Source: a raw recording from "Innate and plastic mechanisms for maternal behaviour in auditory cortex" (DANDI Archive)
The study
The authors image calcium in excitatory or inhibitory neurons of the auditory cortex of female mice while playing pure tones, recorded pup distress calls, or calls morphed in tempo. They ask how much of the cortex's sensitivity to pup calls is innate, and how experience with pups and oxytocin shape it.

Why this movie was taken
It is one of many recordings, not chosen for what it shows, so it may be uneventful. Mouse NV108 (C57BL/6) is a pup-naive virgin female, never co-housed with pups, imaged on three consecutive days as a control for hearing calls under the microscope. This is day 1. Prototypical calls (those with the most common interval between syllables) were played; the session label lists calls 71b, j6a and 61f. Sound times are not stored. One grey panel shows in vivo two-photon imaging of a calcium indicator (type not stated) in excitatory neurons; a cell brightens as calcium rises with firing. The clip covers 58.62 s in 230 frames, about 0.26 s apart, from raw frames 153-386 of 1220. Each frame is a running mean of 5 frames (1.3 s), lightly smoothed, so fast changes are blurred; flickering grain is photon noise. Contrast is fixed. Motion and bleaching are not corrected. Scale is not recorded; the picture may be rotated or mirrored.

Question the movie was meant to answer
Do excitatory neurons in the auditory cortex of a pup-naive female change brightness while prototypical pup calls are played and, if so, which cells and when?

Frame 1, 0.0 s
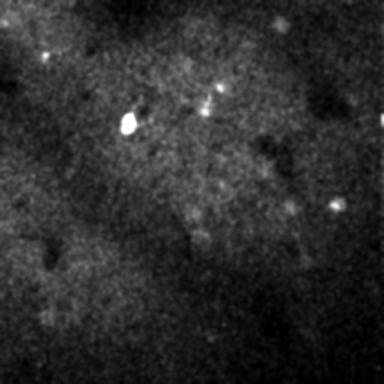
These are excitatory neurons of the auditory cortex in a living female mouse, embedded in neuropil, the felt of dendrites and axons through which they receive input. When such a neuron fires, voltage-gated channels admit calcium, the indicator binds it and the cell brightens; pumps and buffers then clear the calcium over a second or so. Sound reaches these cells through the thalamus and local circuits, and in other work cortical responses to sound are usually sparse, with inhibition restricting which cells fire. This female has never lived with pups, so the recording probes what her cortex does with prototypical calls before any maternal experience.

At this moment most of the population looks quiet: the neuropil gives a low, grainy glow, and only a few somata stand out faintly. One cell body saturates the display and puts out a thin process; it could be firing strongly, or be overfilled with indicator or unhealthy, and a single frame cannot separate these. Near it, two small bright bodies, one with a short process, may be small somata or dendrite segments crossing the plane. The dark patches are probably blood vessels, or shadows of vessels above. Whether a call is playing is unknown, so this frame serves as a reference, not as evidence of a response.

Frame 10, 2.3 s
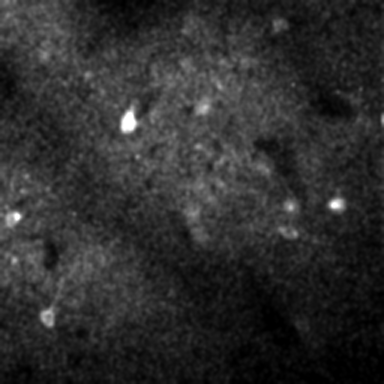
A scattered set of neurons probably begins firing together, over a rise in calcium in the surrounding neuropil. Between 1.5 and 2.0 s a neuron in the lower-left neuropil brightens along with a thin process, probably a dendrite into which spikes spread and admit calcium. Its dark centre suggests the indicator is kept out of the nucleus. Three structures along the left edge, a faint elongated cell below the right-hand pair of somata and the brighter soma of that pair rise in the same window. The neuropil pools many axons and dendrites, and it brightens most around the left-edge cells and weakly elsewhere. Shared input, perhaps a call, therefore explains the timing better than independent firing, although a spontaneous network burst would look the same.

Others follow their own course. Of the two small bodies near the saturated cell, one dims steadily, as expected when calcium is cleared after earlier activity, while the other holds until about 1.5 s and then begins to fall. On the right, the fainter soma peaks near 1 s. The saturated soma stays bright, though clipping hides any modulation. The tissue slips sideways near 1.5 s by only about a tenth of a soma's width, too little to bring these cells into view.

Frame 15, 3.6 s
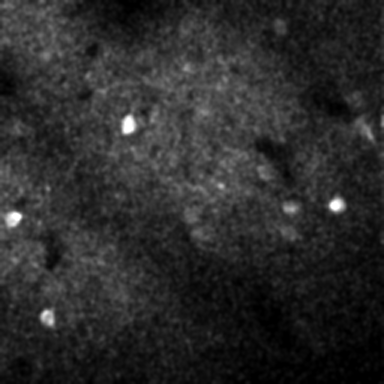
The neurons that brightened together now peak and start to clear their calcium while the neuropil falls back, as one shared volley of input would produce. The elongated cell below the right-hand pair peaks first, near 2.6 s, and is well down by 3.6 s. The left-edge and lower-left neurons peak near 2.8-3.1 s and remain bright. The lower-left cell's dendrite fades after 3.1 s ahead of its soma; in other work proximal dendrites clear calcium faster than cell bodies (PMC6664352), so this order needs no change in what is being sectioned. The bright right-hand soma also peaks near 3.1 s but barely declines, perhaps because it keeps firing.

Other cells are on separate schedules. The soma in the central neuropil fades between 2.0 and 3.1 s, the saturated neuron begins to dim and loses its process, and an elongated structure at the right edge starts to brighten only after 3.1 s, once the group has peaked.

Small unlabelled gaps look sharper in some frames, but no more than photon noise produces, and the fine texture of the neuropil stays the same. A slide to another depth is therefore not supported, although focus changes smaller than a soma cannot be excluded.

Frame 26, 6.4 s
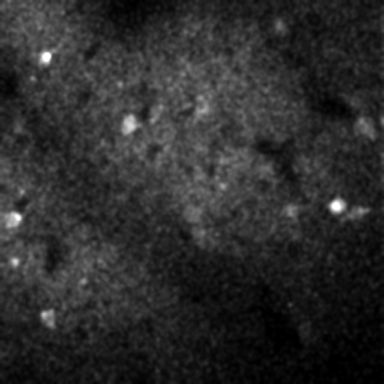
A small structure in the upper-left neuropil probably undergoes a calcium rise. It is faintly visible at 3.6 s, stays dim until 5.4 s, then brightens sharply by 5.9 s and more by 6.4 s. The 1.3 s averaging stretches this onset, so the real rise could be faster. It may be a small soma or a dendrite cut in cross-section.

The left-edge and lower-left cells that peaked near 3 s probably fire a second, weaker time. One left-edge structure, which had returned to baseline by 4.6 s, climbs again from 4.9 s to a new peak near 6.1 s, its brighter neighbour interrupts its decline at the same moment, and the neuropil on that side brightens with them. A soma in the central neuropil, where one of the two small bodies lay at the start, also rises from about 5.4 s.

The formerly saturated neuron dims and no longer clips, with a brief rebound near 5.1 s, so its brightness is not fixed as simple overfilling would predict. Calcium clearance after strong firing fits. On the right, the elongated structure peaks near 4.4 s and then fades slowly, while a process emerges beside the bright right-hand soma from 5.4 s. Activity remains confined to a minority of cells, and without sound times none can be tied to a call.

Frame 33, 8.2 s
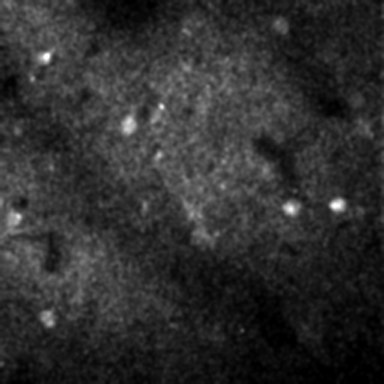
A soma in the right-hand neuropil, just left of the steadily bright cell, probably fires in this interval and is the strongest candidate so far. It is faint at 6.4 s, climbs through 6.9-7.2 s and stays bright from 7.7 to 8.2 s, while its neighbour brightens no further. Averaging would stretch an abrupt calcium rise into about this ramp. A tiny spot beside the formerly saturated neuron, perhaps a dendrite in cross-section, rises over the same period, peaks near 7.5 s and is already dimming by 8.2 s.

The central soma, a ring around a dark nucleus, peaks near 6.9 s and then fades over more than a second, as calcium clearance would produce. The upper-left structure now shows a short process, favouring a dendrite or small soma, and its brightness has eased. The left-edge and lower-left neurons stop declining for a moment.

Meanwhile the neuropil climbs, most strongly in the lower-left tissue. Neuropil calcium reflects many axons and dendrites at once, so this suggests that input to the area is growing even though few somata fire. The neuropil pattern and the vessel-like gap keep their form within noise, so a change of depth is not needed to explain these events.

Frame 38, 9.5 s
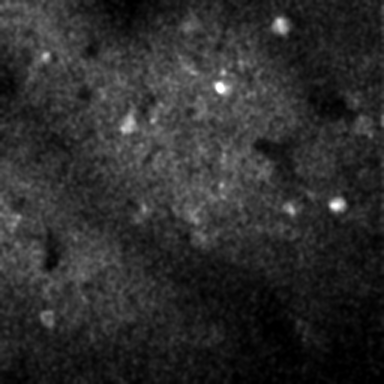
A structure in the upper central neuropil probably fires abruptly. Nothing stands out there at 8.4 s; it is faint at 8.7 s, then climbs to near clipping by 9.5 s. Averaging would turn a sudden calcium rise into such a ramp. It occupies the site of one of the two small bodies that were bright at the start, so the same small soma or dendrite has probably become active again. The upper-right soma starts slightly earlier, near 8 s, and more than doubles in brightness by 9.5 s.

Both rises overlap a swell of calcium in the neuropil that peaks near 8.4 s, when the lower-left tissue is about 18% brighter and the central neuropil about 8%. Common input is therefore likely, though it recruits few somata. This could be a sound response or spontaneous network activity.

Elsewhere calcium is being cleared. The left-edge and lower-left neurons decline gradually from about 8.5 s, and the right-hand soma that fired near 7.7 s is already half down. These declines take a second or more and differ between cells, unlike the simultaneous loss expected if the plane had moved.

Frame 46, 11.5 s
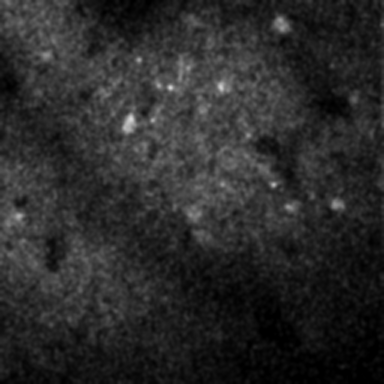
The cortex quietens: the neurons active around 8-10 s clear their calcium and the neuropil sinks toward its lowest level so far. The upper central structure peaks at clipping near 9.7-10.0 s and then falls progressively, reaching about half of its rise by 11.2 s. Its decline is slower than its rise, which took about a second even after averaging, as expected of a calcium transient.

The bright right-hand soma fades steadily from about 9 s, the upper-right soma settles to an intermediate level, and the lower-left neuron, still a ring around its nucleus at 9.5 s, merges into the neuropil over about two seconds. Each cell follows its own time course, which fits separate clearance better than a common exit from the plane.

Small events continue in the quiet background. A left-edge neuron brightens weakly again from 10.8 s. A fibre and paired spots near the upper central structure, probably fine dendrites or axons, become visible by 11.3 s, and since the neuropil texture around them is unchanged they more likely gained calcium than entered the plane.

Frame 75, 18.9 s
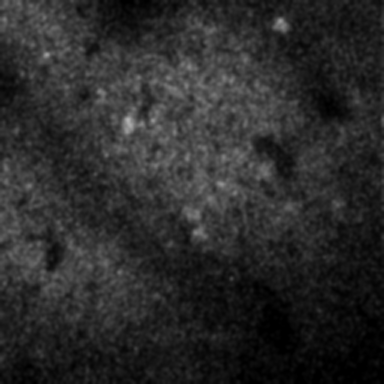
The main event is a swell of calcium in the upper and central neuropil near 16 s, with a few small puncta as its sharpest signs. In the lower central neuropil the puncta, probably dendrites or axons in cross-section, rise from about 15 s, peak near 16.1-16.4 s and are gone or faint by 18 s. A structure in the upper-left corner rises and falls with them. Upper-left neuropil brightens by about 15% and central neuropil by about 7%, so the puncta are probably the most active fibres within a broader volley of input. Few somata respond, which fits sparse firing; in awake rats a sound typically drives strong firing in fewer than 5% of auditory cortical neurons at any instant (PMC2214813).

Otherwise the cells are quiet. The bright right-hand soma declines smoothly to its lowest level by about 18 s, far longer than a single transient, so it was probably winding down from prolonged firing. Its fainter neighbour has reached baseline, the upper-right soma stays bright with small fluctuations, and the formerly saturated neuron varies by only about 10%. The upper central processes have vanished by 14.1 s, by calcium clearance. Unlabelled gaps and neuropil texture keep their form within noise.

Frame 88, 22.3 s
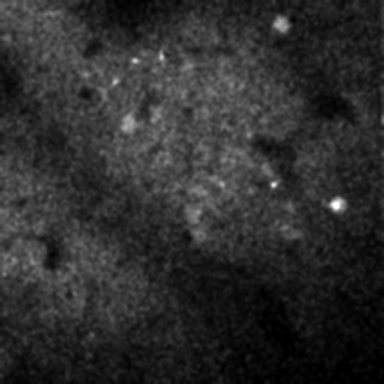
A lower right-hand neuron probably fires again, making it a strong candidate for activity. It had faded almost into the neuropil by 18.9 s, then rises in place at 19.5 s, is bright by 20.0-20.5 s, dips at 21.0 s and climbs to near clipping by 22.3 s. Two bouts of firing, with partial calcium clearance between them, would give this course. The upper-right soma starts to brighten at almost the same moment, near 19.2 s, and peaks about half a second later, but it does not follow the second bout. The two cells may share some input while keeping their own firing.

In the upper-left neuropil a row of puncta emerges from about 21.2 to 22.3 s, and another punctum beside the vessel-like gap brightens in step with them. The row is probably one beaded axon or dendrite, or several fibres in cross-section. Their common timing with the second somatic bout fits a shared rise in calcium.

The right-hand soma keeps its position throughout and the surrounding neuropil pattern is unchanged, so passage through the plane is not needed. The wider population shows no coordinated response.

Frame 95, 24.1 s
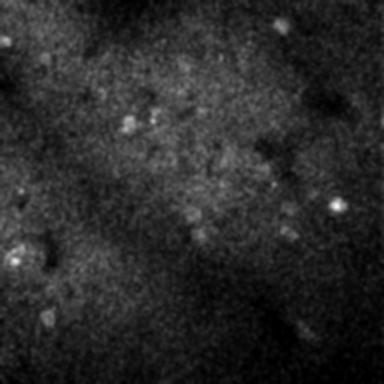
A shared volley of input sweeps the area, and the same small group of cells that brightened near 2-3 s responds again. From about 22.3 s the neuropil brightens everywhere, by about 24% near the left edge, 13% in the lower-left tissue and 6% in the centre, and peaks near 23.0 s. Two left-edge structures, the lower-left soma and the elongated cell below the bright right-hand neuron rise with it and peak at 23.0-23.3 s; a punctum near the left edge follows at about 23.6 s. The lower-left soma shows a rim, suggesting that indicator is kept out of its nucleus. All begin to fade by 24.1 s, and the neuropil is back at baseline, as a brief calcium entry followed by clearance would produce.

A change of depth does not explain this. The left-edge neuron that was brightest near 3 s barely responds now, although its neighbours do, and the neuropil brightens and recovers within two seconds while keeping its texture. Repetition of the same ensemble with a field-wide rise makes a sensory input, perhaps a call, more likely, though a recurring spontaneous burst remains possible.

The beaded row in the upper-left neuropil and the punctum beside the gap fade over about a second, by clearance. The bright right-hand neuron dims only slightly, consistent with sustained calcium.

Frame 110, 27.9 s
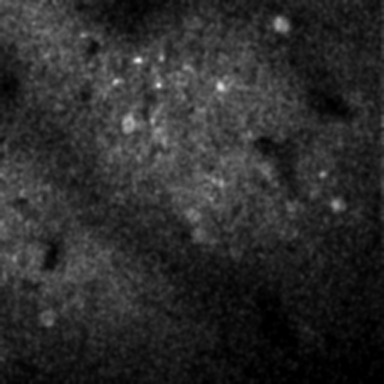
A neuron beside the formerly saturated cell probably fires, and it is the most convincing single-cell event so far. Absent at 24.1 s, it appears at 24.6 s as a ring around a dark nucleus, peaks at 25.3 s with a thin process, then drops and levels off, leaving a faint glow at 27.9 s. This fast rise and slower decline fit calcium entry and clearance, and its neighbour barely changes meanwhile.

The compact upper central structure, perhaps a dendrite or small soma, follows about a second later: faint at 25.3 s, clipping by 26.1 s and dimming by 27.9 s. It is the site that clipped near 9.7 s, so it fires repeatedly. The lower-left soma and the left-edge structures brighten again at about 26.6 s, more weakly than near 23 s. The bright right-hand neuron ends its long bout, fading steadily from 26 s.

The puncta in the upper-left neuropil at 27.9 s lie where the beaded row stood at 22.3 s. The same fibres have probably become active again. The formerly saturated neuron now shows a dark nucleus, making unhealthy overfilling less likely. Neuropil calcium dips just after the volley near 23 s, perhaps because inhibition or reduced input follows it.

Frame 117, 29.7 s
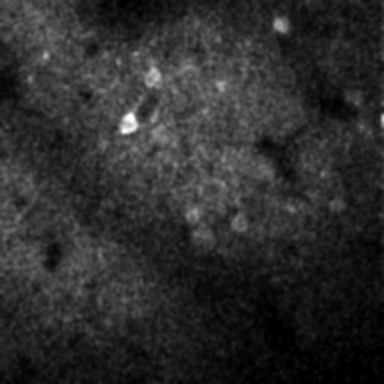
Several cells in different parts of the field probably fire together from about 29 s. A soma above the unlabelled gap, a round soma in the lower central neuropil, the formerly saturated neuron and two structures at the right edge all begin to rise between 28.9 and 29.4 s, as the central neuropil brightens by about 6%. The formerly saturated neuron jumps from a ring-like section to clipping by 29.7 s, with a thin process now visible along the gap; this abrupt rise, after some twenty seconds at a low level, fits a strong burst of spikes. Common input would explain the timing, although nothing here shows whether it was a sound.

The upper-right soma takes a different course, rising from 27.4 s to a peak near 28.7 s and then easing. The upper-left puncta fade by calcium clearance, and the lower-left soma and lower right-hand neuron continue to dim.

The gap beside the formerly saturated neuron looks wider and darker, but next to a clipped soma such contrast is hard to judge, and the wider neuropil pattern is unchanged. A slight change of focus could contribute to the outlines, yet it would not make cells far apart light up together.

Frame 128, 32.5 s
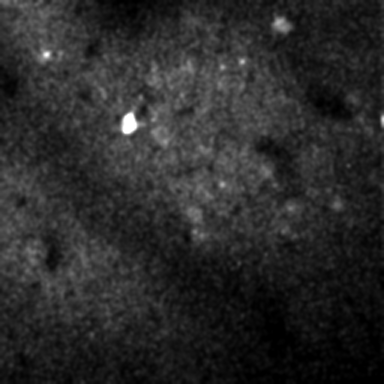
The formerly saturated neuron probably sustains high calcium through repeated firing. It clips throughout from 30.2 s, although clipping would hide decay or further bursts. Its process, likely a dendrite, is brightest at 30.2-30.7 s and is nearly lost by 32.5 s, as expected if thin branches clear calcium faster than the soma.

The neighbouring neuron, probably the one that lit up near 25.3 s, strengthens from 30.7 s, shows a ring around its nucleus at 31.2-31.5 s, peaks near 31.7 s and fades by 32.5 s. A second firing bout fits.

The soma above the gap and the round lower central soma peak together near 30 s and lose most of their rise within about a second, so they share onset, peak and decline. A bright spot at the right edge peaks near 30.7 s and decays more slowly. The small structure in the upper-left neuropil rises twice, near 30.5 and 32.7 s. New puncta in the upper neuropil at 32.5 s are probably active fibres. Apart from the group that began near 29 s, each cell keeps its own timing, and the neuropil subsides.

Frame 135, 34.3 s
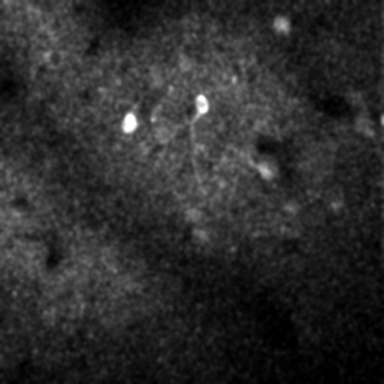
A neuron in the central neuropil probably fires strongly and is now the clearest somatic event. Dim at 33.3 s, it appears at 33.8 s as a ring around a dark nucleus, then brightens to near clipping by 34.3 s. A process leaves its base and forks, with one long, thin branch running through the neuropil and a fainter one toward the neuron beside the formerly saturated cell. These are probably dendrites admitting calcium as spikes spread into them. The soma lies where one of the two small bodies was bright at the start and where a faint ring peaked near 7 s, so this is probably the same cell firing again.

The soma beside the vessel-like gap on the right brightens with a process over the same half second, and the neuropil swells across the field, by about 8% in the centre and the lower left. Shared input, possibly a call, could drive both cells, but most somata stay dim. The elongated cell, left-edge structures and lower-left soma that lit up together near 23 s brighten only weakly at most.

The upper puncta fade, as brief fibre activity would, and the neuropil texture is unchanged.

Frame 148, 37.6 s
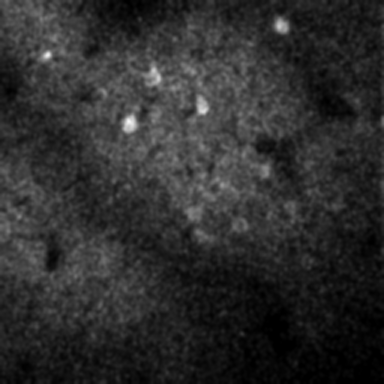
The central neuron and the soma beside the vessel-like gap probably finish a shared bout of firing and clear their calcium together, which strengthens the case for common input. Both peak near 35 s, stay bright at 35.3 s and dim markedly by 36.6 s. The central cell's long dendrite fades first, leaving only a stump by 35.3 s; thin branches can clear calcium faster than the soma. The central neuron then brightens slightly again by 37.6 s, perhaps with a few further spikes, while its partner does not. The formerly saturated neuron also dims, stepping below clipping from about 35.3 s, while the upper-right soma holds steady, so bleaching or a uniform loss of focus is unlikely.

A new event begins at the end. From about 37.1 s an upper central soma with a short process appears, and at the same moment a faint ring emerges in the lower central neuropil. These are the sites of the soma above the gap and the round soma that rose together near 29 s, so the same pair is probably firing a second time, some eight seconds later. The neuropil begins to brighten with them. The structure in the upper-left neuropil strengthens from 36.6 s.

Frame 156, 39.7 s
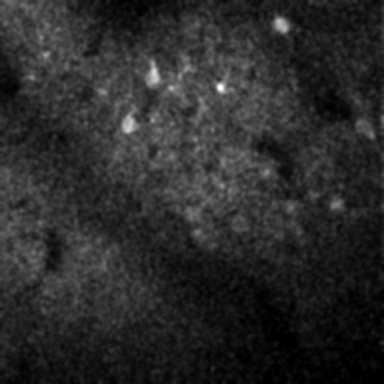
The upper central neuron fires a short bout together with the lower central ring cell. Its soma and two processes brighten to clipping by 38.4-38.7 s while the ring around its nucleus stays recognisable, and the lower cell peaks at the same frame. Both did this near 30 s, so they form a recurrent pair. Neuropil brightens at the same time, by about 12% in the upper and central tissue, so the pair probably rides on a volley of common input. No call can be assigned.

The compact upper central structure that clipped near 10 and 26 s follows: faint at 38.1 s and clipping by 38.9 s. A thin process appears beside it by 39.7 s, so it may be a dendrite or small soma. An elongated soma at the right edge brightens last, near 39.7 s.

Other cells are clearing calcium. The central neuron loses its small rebound and is faint by 39.2 s, the formerly saturated neuron keeps dimming, and the lower ring fades to a disc. As the upper central and formerly saturated somata dim, their tapered processes stand out, pointing the same way, as apical dendrites of neighbouring pyramidal cells would. A small change of focus could sharpen these outlines, but the neuropil shows no slide to another depth.

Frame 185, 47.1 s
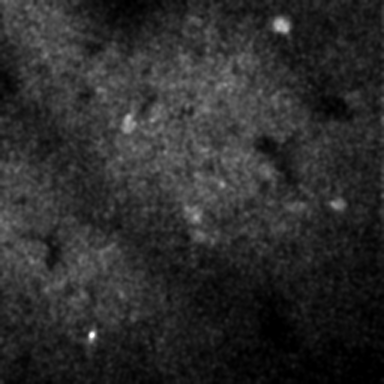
Most of the previously active cells fall quiet while single cells fire one after another. A ring-like soma near the upper border rises from 40.2 s, peaks near 41.5 s and is nearly gone by 43.5 s, and a structure in the upper-left corner peaks near 42.5 s. In the lower-left tissue a small structure begins to rise after 44 s, is near clipping by 45.8 s and still bright at 47.1 s. A faint tail suggests a small soma or a dendrite cut in cross-section, with sustained calcium entry.

The upper central neuron ends its bout: it holds a plateau to 41.0 s, then dims through 42.2 s and is lost by 43.5 s, a decline of about two seconds that fits calcium clearance. The formerly saturated neuron declines slowly and then levels off.

The upper-right soma fades to a weak glow by 43.5 s and then nearly doubles by 45.1 s, staying bright, while the lower right-hand neuron rises more briefly and peaks near 44.3 s. Their different time courses suggest firing rather than an excursion in depth, so the upper-right soma is an active cell and not a steady reference. The neuropil stays low throughout, so these look like isolated cellular events and not a shared response.

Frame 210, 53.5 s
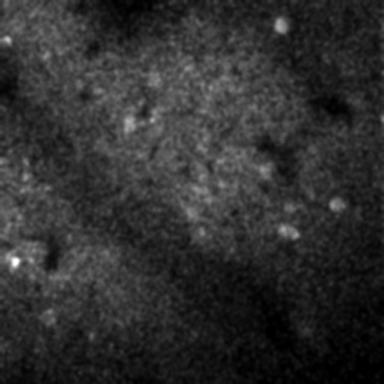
The recurrent pair fires a third time, and then the ensemble seen near 23 s returns. The neuron just above the unlabelled gap, the same upper central cell active near 30 and 38 s, appears by 48.1 s as a ring around its nucleus, clips by 49.1 s with a short process, then fades over about three seconds. The ring-like soma in the lower central neuropil rises and peaks with it. The upper-right and lower right-hand somata had risen slightly before, near 48 s, with neuropil in the lower left, so shared input is probable. The lower-left structure dims throughout.

From about 52.5 s the neuropil brightens across the field, and two left-edge structures, the lower-left soma and the elongated cell below the right-hand neuron rise together, along with scattered puncta. The same cells did so near 2-3 s and 22-23 s. The intervals, about 20.5 and 31 s, are close to two and three times 10.2 s, as regular playback would give. Repeated sensory input is therefore the best reading of this group, though sound times are needed to prove it. A return to one depth is unlikely, because the neuropil brightens within a second while its texture stays the same.

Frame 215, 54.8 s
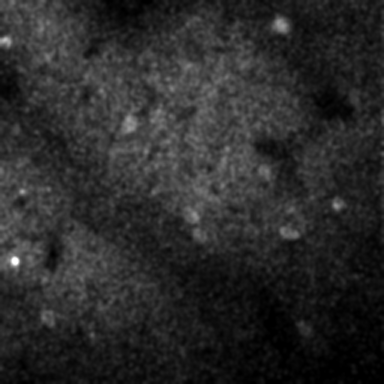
The shared volley peaks and the responding group begins to clear its calcium. Neuropil calcium is highest near 53.8 s, about 19% up at the left edge, 12% in the lower left and 11% in the centre, and is already falling by 54.8 s. The elongated cell below the right-hand neuron peaks first, near 53.8 s, and dims into a crescent; the left-edge structures and the lower-left soma peak at 54.0-54.3 s. The elongated cell also led slightly near 23 s and near 3 s, so the order of this group is repeatable. One left-edge structure is still near clipping at 54.8 s while the fainter flank beside it fades, as different compartments clearing calcium at different rates would do. The lower-left soma shows a ring around its nucleus, and a faint soma in the dark tissue at the lower right reappears as it did after 23 s.

In the left neuropil, two puncta joined by a thin line at 54.0-54.3 s, probably a stretch of beaded axon or dendrite, mostly fade by 54.8 s. The lower right-hand neuron only declines, so the response is selective. The unlabelled gaps change no more than photon noise allows. The response fits common input, but whether it was a call cannot be read from these frames alone.

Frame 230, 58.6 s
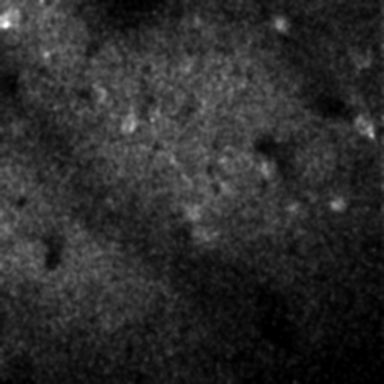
The group clears its calcium and the neuropil sinks below its usual level, as it did just after the volley near 23 s. Inhibition or reduced input may follow each volley. The elongated cell, the lower-left soma and the left-edge structures fade at their own rates: the first two are nearly lost by 56.3 s, while the bright left-edge structure falls smoothly from near clipping at 54.8 s and still glows at 56.3 s. This gradual, staggered decay fits calcium clearance after a burst.

From about 57 s a new set becomes active. A structure in the upper-left corner climbs to clipping by 58.6 s, the upper-left structure that fired near 6 s brightens again, and the elongated soma at the right edge, active near 4 s, starts to rise. The lower right-hand neuron, at its dimmest near 56.6 s, recovers to a peak near 58.1 s. Upper-left neuropil brightens with them, so shared input is possible, but these cells are not the group that lit up near 54 s.

The formerly saturated neuron changes little and the upper-right soma fades gradually. The clip ends with firing still confined to a minority of cells at any moment.

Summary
Excitatory neurons fire when thalamic and local input outweighs inhibition. Spikes then admit calcium, the indicator brightens, and pumps and buffers clear the calcium. In this pup-naive female's auditory cortex, most somata were dim at any moment while small sets fired in turn. Three kinds of activity appear. Single cells fired alone, such as the neuron beside the formerly saturated cell (25.3 s). A pair, the upper central neuron above the unlabelled gap and a ring-like cell in the lower central neuropil, fired together three times (30, 38.4 and 49 s). A third ensemble of two left-edge structures, the lower-left soma and the elongated right-hand cell rose together near 2.8, 23.3 and 54.0 s, each time with calcium rising across the neuropil. The formerly saturated neuron was high at 0 s, declined by 9.5 s, clipped again from 29.7 to about 35 s, then dimmed.

Neuropil texture was as alike between moments half a minute apart as between moments 1.5 s apart, and unlabelled gaps varied no more than noise. Tissue slipped sideways by about a tenth of a soma's width in the first seconds. Slides in depth large enough to swap cells are therefore not supported; smaller changes of focus remain possible. Most brightenings show the fast rise and slower decay of calcium.

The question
Yes, excitatory neurons changed brightness, and one group probably did so in time with playback. The neuropil rises that accompany the third ensemble begin at raw frames 163, 244 and 364, close to multiples of 40 frames (10.2 s). In another pup-naive female hearing prototypical calls, neuropil rises begin at raw frames 163, 243 and 283, the same schedule and phase, and in a recording with pure tones many rises follow a 20-frame schedule. This suggests fixed presentation times at about 2, 12, 22.5, 33, 43 and 53 s here, with responses at three of the six. The central neuron and the soma beside the right vessel-like gap, which fired together from about 34 s, could be a late response at a fourth.

The inference has limits. Sound times are not stored, the schedule was noticed after looking, six presentations are few, and the remaining three comparison recordings show no clear match. The recurrent pair and several neuropil swells (near 8, 16, 30, 38 and 48 s) fall off the schedule and are probably spontaneous. Which call, if any, drove each response is unknown, and averaging could hide brief or weak ones.

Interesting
1. The third ensemble answered three presumed presentations and skipped three. It may prefer one call, or respond unreliably; in other work repeats of the same sound recruit differing ensembles in auditory cortex (PMC12685297). Confidence: moderate for time-locking, low for preference. Test: align the full recording to sound times and call identity.

2. The recurrent pair fired together off the presumed schedule, and its two traces correlate at 0.87, against at most 0.55 after shifting one in time. Shared local or thalamic input could bind them. Confidence: moderate for co-firing, low for cause. Test: correlate them in silence and during calls, with movement and arousal recorded.

3. Neuropil calcium dipped just after the volleys near 23 and 54 s. This may be inhibition, withdrawal of input or indicator kinetics. Confidence: low. Test: average the neuropil over all presentations, and image inhibitory neurons in the same protocol.

4. The formerly saturated neuron held high calcium for seconds, then showed a dark nucleus. This could be sustained firing, slow clearance or heavy expression. Confidence: low. Test: depth stacks and targeted electrophysiology.

